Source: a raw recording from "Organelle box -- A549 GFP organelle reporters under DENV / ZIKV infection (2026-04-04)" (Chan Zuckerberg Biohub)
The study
Live human lung adenocarcinoma A549 cells, each well carrying one GFP-tagged organelle marker, were imaged in 3D every 6 h on a spinning-disk confocal, either uninfected or infected with Dengue or Zika virus. The GOLGA2 line has two wells per condition.

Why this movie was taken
It is one of 18 uninfected control fields for this marker (wells B1 and B4; this one is B4), for comparison with the infected wells. Nobody chose it for what it shows, so it may be uneventful. Left, grey: GFP-tagged GOLGA2, a Golgi apparatus marker, as a maximum projection that may not span the whole cell depth; gamma 0.7, fixed contrast, the brightest parts can saturate. Right, grey: label-free phase, one plane, reconstructed from brightfield. Five frames at 0, 6, 12, 18 and 24 h after the first frame; filming began a few hours after virus was added to the infected wells. Scale 0.352 µm per pixel. Cells can move, divide or detach unseen between frames. Bleaching, drift and focus are uncorrected. The predicted nucleus and membrane channels are not shown.

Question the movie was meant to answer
Without virus, what do the Golgi marker's shape, position and brightness, and the cells' number and form, do over 24 h?

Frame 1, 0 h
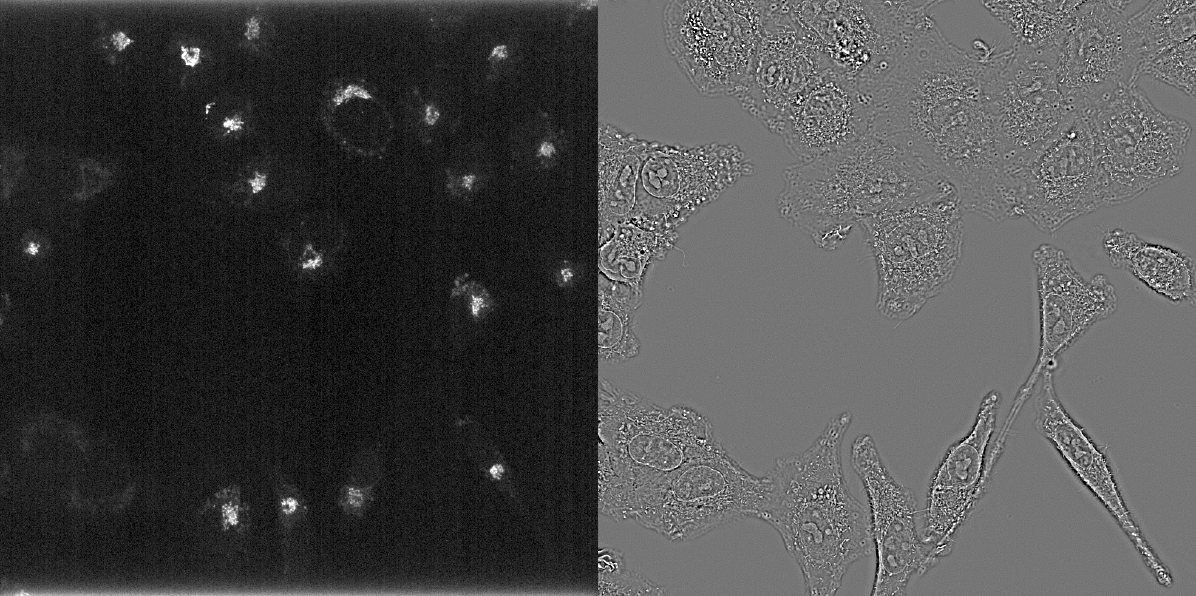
These A549 lung carcinoma cells carry GFP on GOLGA2 (GM130), a matrix protein on the cis face of the Golgi, where cargo arrives from the ER. In other mammalian cells, GM130 helps tether incoming vesicles and link stacks into a ribbon, while microtubules and dynein gather that ribbon near the centrosome; the ribbon breaks up for mitosis and reforms afterward. Flaviviruses replicate on ER membranes and mature through the Golgi, so this uninfected field shows how much Golgi form varies without virus.

Most labelled cells now hold one compact, bright Golgi, as expected in interphase, and no cell looks clearly rounded for division. The close-up resolves the clusters into lumps and short strands, some around a dim centre, consistent with a folded ribbon. One cell with a large nucleus instead drapes its Golgi along one side, with faint puncta around the rest of the nucleus, perhaps scattered Golgi elements. Several cells along the left carry only weak, diffuse perinuclear signal, probably from low tag expression, though a Golgi outside the projected depth could contribute.

The culture is subconfluent: flat cells share contacts in islands, while spindle-shaped cells extend long processes over open substrate, leaving room to migrate and proliferate.

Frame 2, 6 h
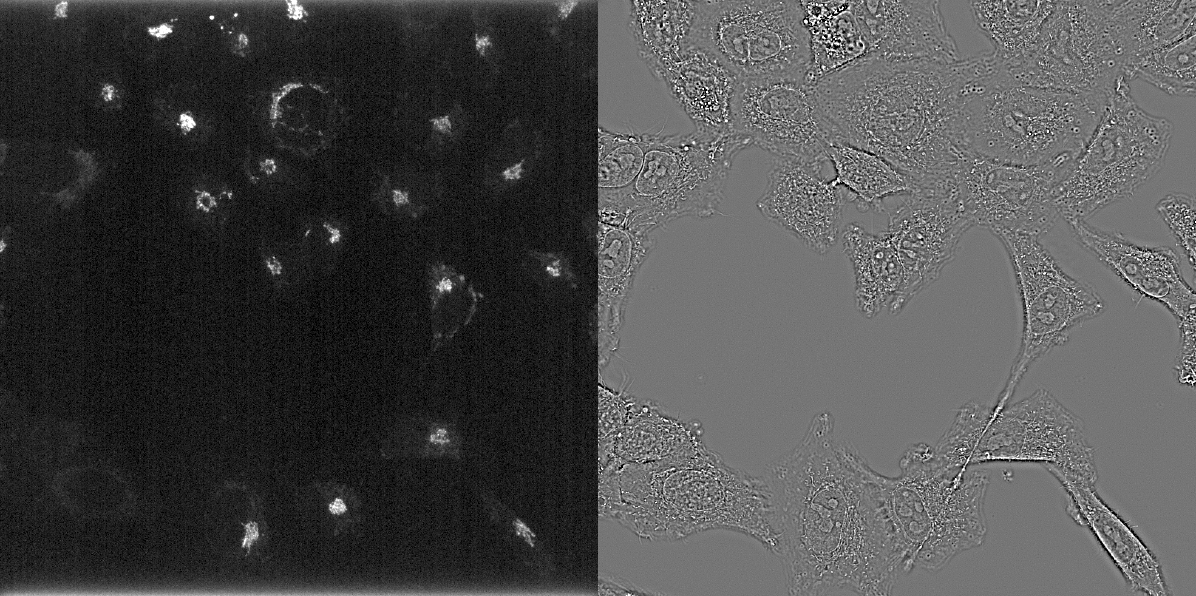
The uninfected cells keep remodelling their Golgi while they move and probably proliferate. In the cell with the large nucleus, GOLGA2 has spread from a thick cap into a longer, thinner arc, with broken strands across and around the nucleus. The ribbon has probably stretched along the nuclear envelope. In RPE1 cells the Golgi is compact in G1, extends along the envelope during S phase and largely encircles the nucleus in G2 (PMC7290758), so this cell may be preparing to divide, but it is still flat and nothing here reports its cell-cycle stage. The triangular cell near the open substrate likewise keeps a compact Golgi but now also shows fine strands curving around its nuclear region.

At the island's lower edge, where two bright Golgi clusters sat, four now lie in two close pairs, within smaller cells. Each carries roughly half to four-fifths of the GOLGA2 signal of an earlier cluster. Two unseen divisions are the likeliest reading, with each daughter's Golgi already reassembled, though migration could contribute. Two of these Golgi, in one pair of cells, form rings, perhaps ribbons wrapped around a centrosome.

Below, formerly slender cells have spread and made broader contacts. The dim cells at left remain dim, supporting low tag expression.

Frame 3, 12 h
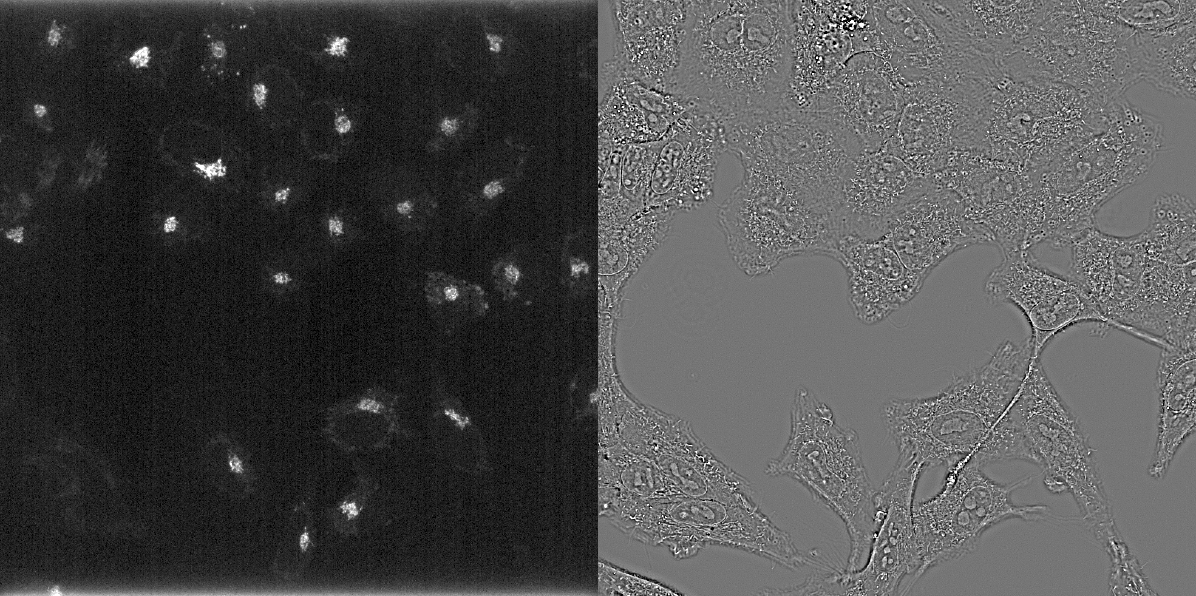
The uninfected cells keep their Golgi gathered beside the nucleus as the population spreads and probably grows. Where the cell with the stretched Golgi lay, two cells now sit side by side, each with a compact cluster on the outer side of a faintly outlined nucleus. This mirrored pair would fit a cell that divided after its Golgi had encircled the nucleus, each daughter then rebuilding a compact ribbon. An equally open reading is that the stretched cell migrated about 40 µm and regathered its ribbon into the very bright cluster nearby. That cluster sits in a flat, broad cell against a wide perinuclear zone faintly ringed by GOLGA2, and covers about the same area as the stretched Golgi did. The other candidate owner, a compact neighbour, would have needed a much larger Golgi. The 6 h gap does not decide between them.

The four cells at the island's lower edge can be matched plausibly to four Golgi now, and both former rings have become compact. The ring was therefore probably a reversible folding or a matter of viewing angle, not lasting damage.

Flat cells have advanced broad edges into open substrate, which has shrunk from about 38% to 29% of the field, and cells below have rearranged. The triangular cell has shortened its body but keeps long, thin processes and some perinuclear strands. The dim cells remain dim.

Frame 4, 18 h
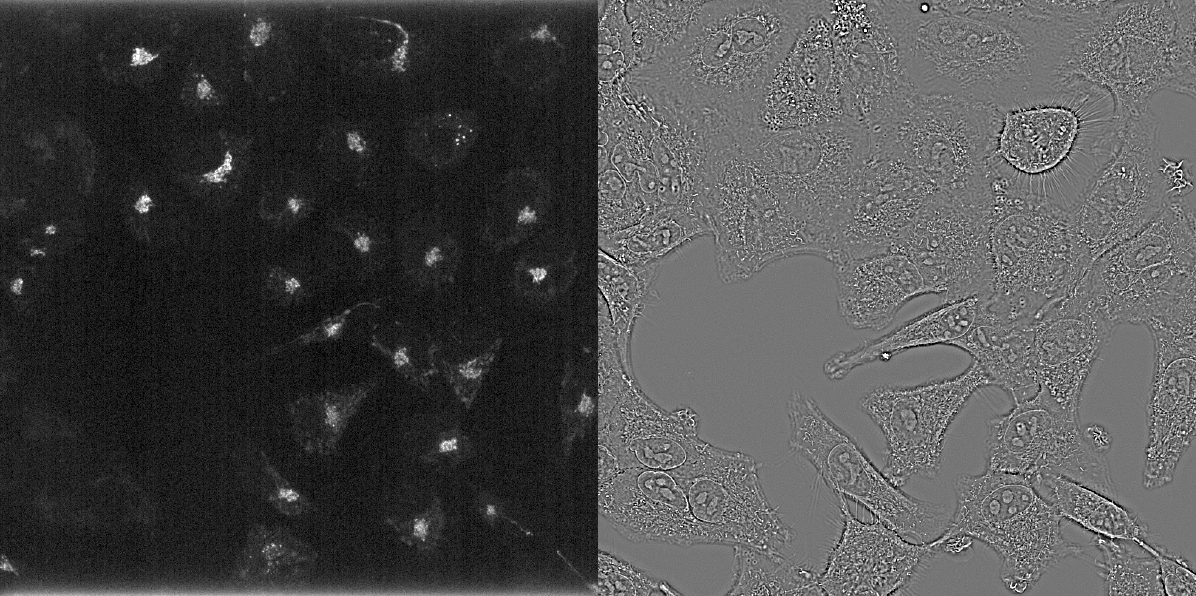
One uninfected cell has probably entered mitosis, giving the clearest sign of division in this field. Amid flat neighbours it has rounded up to about 25 µm across, with thin retraction fibres radiating to its former footprint. Its GOLGA2 is now a diffuse haze around a darker middle, perhaps where chromosomes exclude it, with a few bright puncta to one side. In other mammalian cells, mitotic CDK1 phosphorylates GM130, and this favours importin-α, which competes with the vesicle tether p115 for the same site, so vesicle fusion falls as the ribbon vesiculates (PMC6754406). A stressed, detaching cell is less likely without obvious blebbing. Chromosomes are not shown, so the mitotic stage is unknown.

Elsewhere, Golgi form follows changing cell shape. A newly evident spindle cell beside the gap has a compact Golgi with one faint GOLGA2 strand running into its long process and another arching over its nucleus. In a second slender cell, a small cluster sends a sharp thread about 15 µm along the cell, ending in a bright spot, more like a drawn-out Golgi tubule than diffuse protein. One flat cell near the top has drawn its ribbon into a long, curved tail. A triangular cell below holds a looser, dimmer cluster. Many other cells keep compact perinuclear Golgi. Extensive rearrangement around the gap makes individual lineages uncertain, including that of the earlier triangular cell.

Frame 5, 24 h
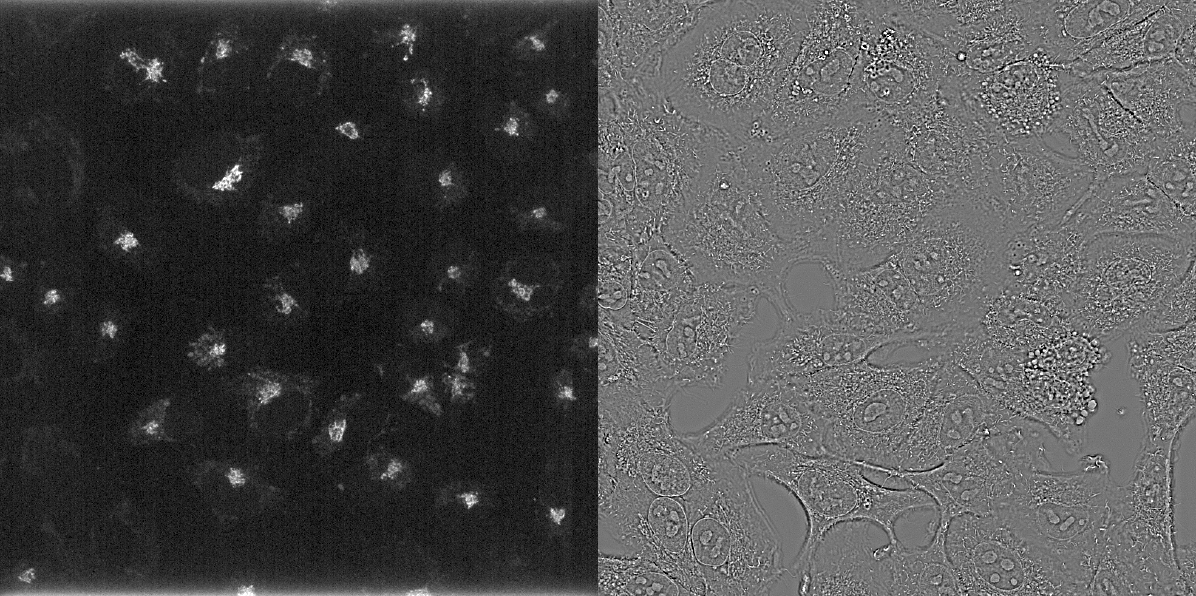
The uninfected cells have closed most of the gap, and each labelled cell that moved in brought its Golgi along. Broad cells now bridge the former open substrate, which has fallen from about 18% to 4% of the field, leaving a few small holes. Roughly 35 GOLGA2 clusters are visible, against just under 30 at 18 h, which fits division plus some migration into view.

The rounded cell is gone. Several modest, compact Golgi lie just beyond its former site, including two in cells that face each other across a straight new boundary, and two of these could belong to daughters that rebuilt their ribbons. However, a cell packed with refractile granules now overlaps the site itself, with a single Golgi over its middle. It could instead be the rounded cell, respread without dividing, or a neighbour that moved in, so completed division is unproven.

The ribbon still varies: one cell has an open mesh, another a bright core with a dimmer lobed fringe, and a third a cluster beside its nucleus with faint strands around it. The long tail near the top is no longer evident.

Beside the remaining gap, a second cell is packed with similar granules over loose, split GOLGA2 clusters; such cells may be stressed or dying, or droplet-laden. So modest Golgi loosening, and even an unhealthy-looking cell, can occur without virus. Elsewhere the Golgi shows no general dispersal or dimming.

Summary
GOLGA2 (GM130) is a cis-Golgi matrix protein. In other mammalian cells it supports a ribbon that microtubules and dynein hold near the centrosome, and that unlinks for mitosis and then reforms. In this uninfected field, most labelled cells keep one compact Golgi beside the nucleus while they spread and rearrange. A large-nucleus cell stretches its Golgi around the nucleus at 0–6 h. By 12 h it has either divided, leaving two compact Golgi at its site, or moved about 40 µm and regathered its ribbon; the 6 h gap leaves both open. Four Golgi replace two at the island's lower edge by 6 h, probably after two divisions, and two of these form rings that are compact by 12 h. At 18 h one cell rounds up amid retraction fibres, with its GOLGA2 reduced to haze and a few puncta, the clearest sign of probable mitosis; its outcome is not seen. By 24 h spreading cells have closed most of the gap and cell contacts are extensive. Some Golgi are meshed, lobed or split, showing that the ribbon is remodelled rather than fixed.

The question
Partly answered. In all five frames, the Golgi in most labelled cells stays perinuclear and compact, with reversible arcs, rings, strands and tails. Visible clusters rise from about 20 at 0 h to just under 30 at 18 h and roughly 35 at 24 h, which fits proliferation plus migration into view, though split Golgi and weakly labelled cells make this an inexact cell count. Cells change from islands and spindles (0 h) to a nearly continuous sheet (24 h), with open substrate falling from about 44% to 4% of the field. The typical signal per Golgi cluster falls by about a fifth between 0 and 6 h and then stays roughly level, while the summed signal rises by more than half. That fits Golgi being shared out at division better than general loss of GOLGA2. Weak cells stay weak, but saturation, focus and projection limit brightness claims. Two other uninfected fields also fill in and gain Golgi clusters over 24 h, but the 6 h gaps prevent firm lineages and hide most divisions, and so few fields cannot set the normal range.

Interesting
1. The Golgi of the large-nucleus cell follows the nuclear envelope at 0–6 h. In RPE1 cells the Golgi extends along the envelope in S phase and largely encircles the nucleus in G2 (PMC7290758), so this cell could be nearing mitosis; polyploidy or a displaced centrosome could also explain it. Confidence is low to moderate; DNA and centrosome labels imaged every 10 min would distinguish these.

2. Granule-rich cells occur without virus. One near the top appears granular from the start, and by 24 h two more are packed with granules, one beside the gap and one overlapping the rounded cell's former site. The granules could be lipid droplets, lamellar bodies (long-cultured A549 cells form them, PMC5085087) or signs of dying. The granules are clear, but their identity is uncertain; neutral-lipid, ABCA3 and caspase-3 or membrane-integrity stains would test it.

3. GOLGA2 strands run along slender cells at 18 h, one into a spindle cell's long process and a sharper thread, about 15 µm long and ending in a bright spot, in another cell. They could be Golgi elements drawn along microtubules during migration or, for the fainter strand, merely diffuse tagged protein in a thin process. Confidence is low to moderate; a second Golgi marker, a microtubule label and brief nocodazole treatment, imaged every few minutes, would separate these.

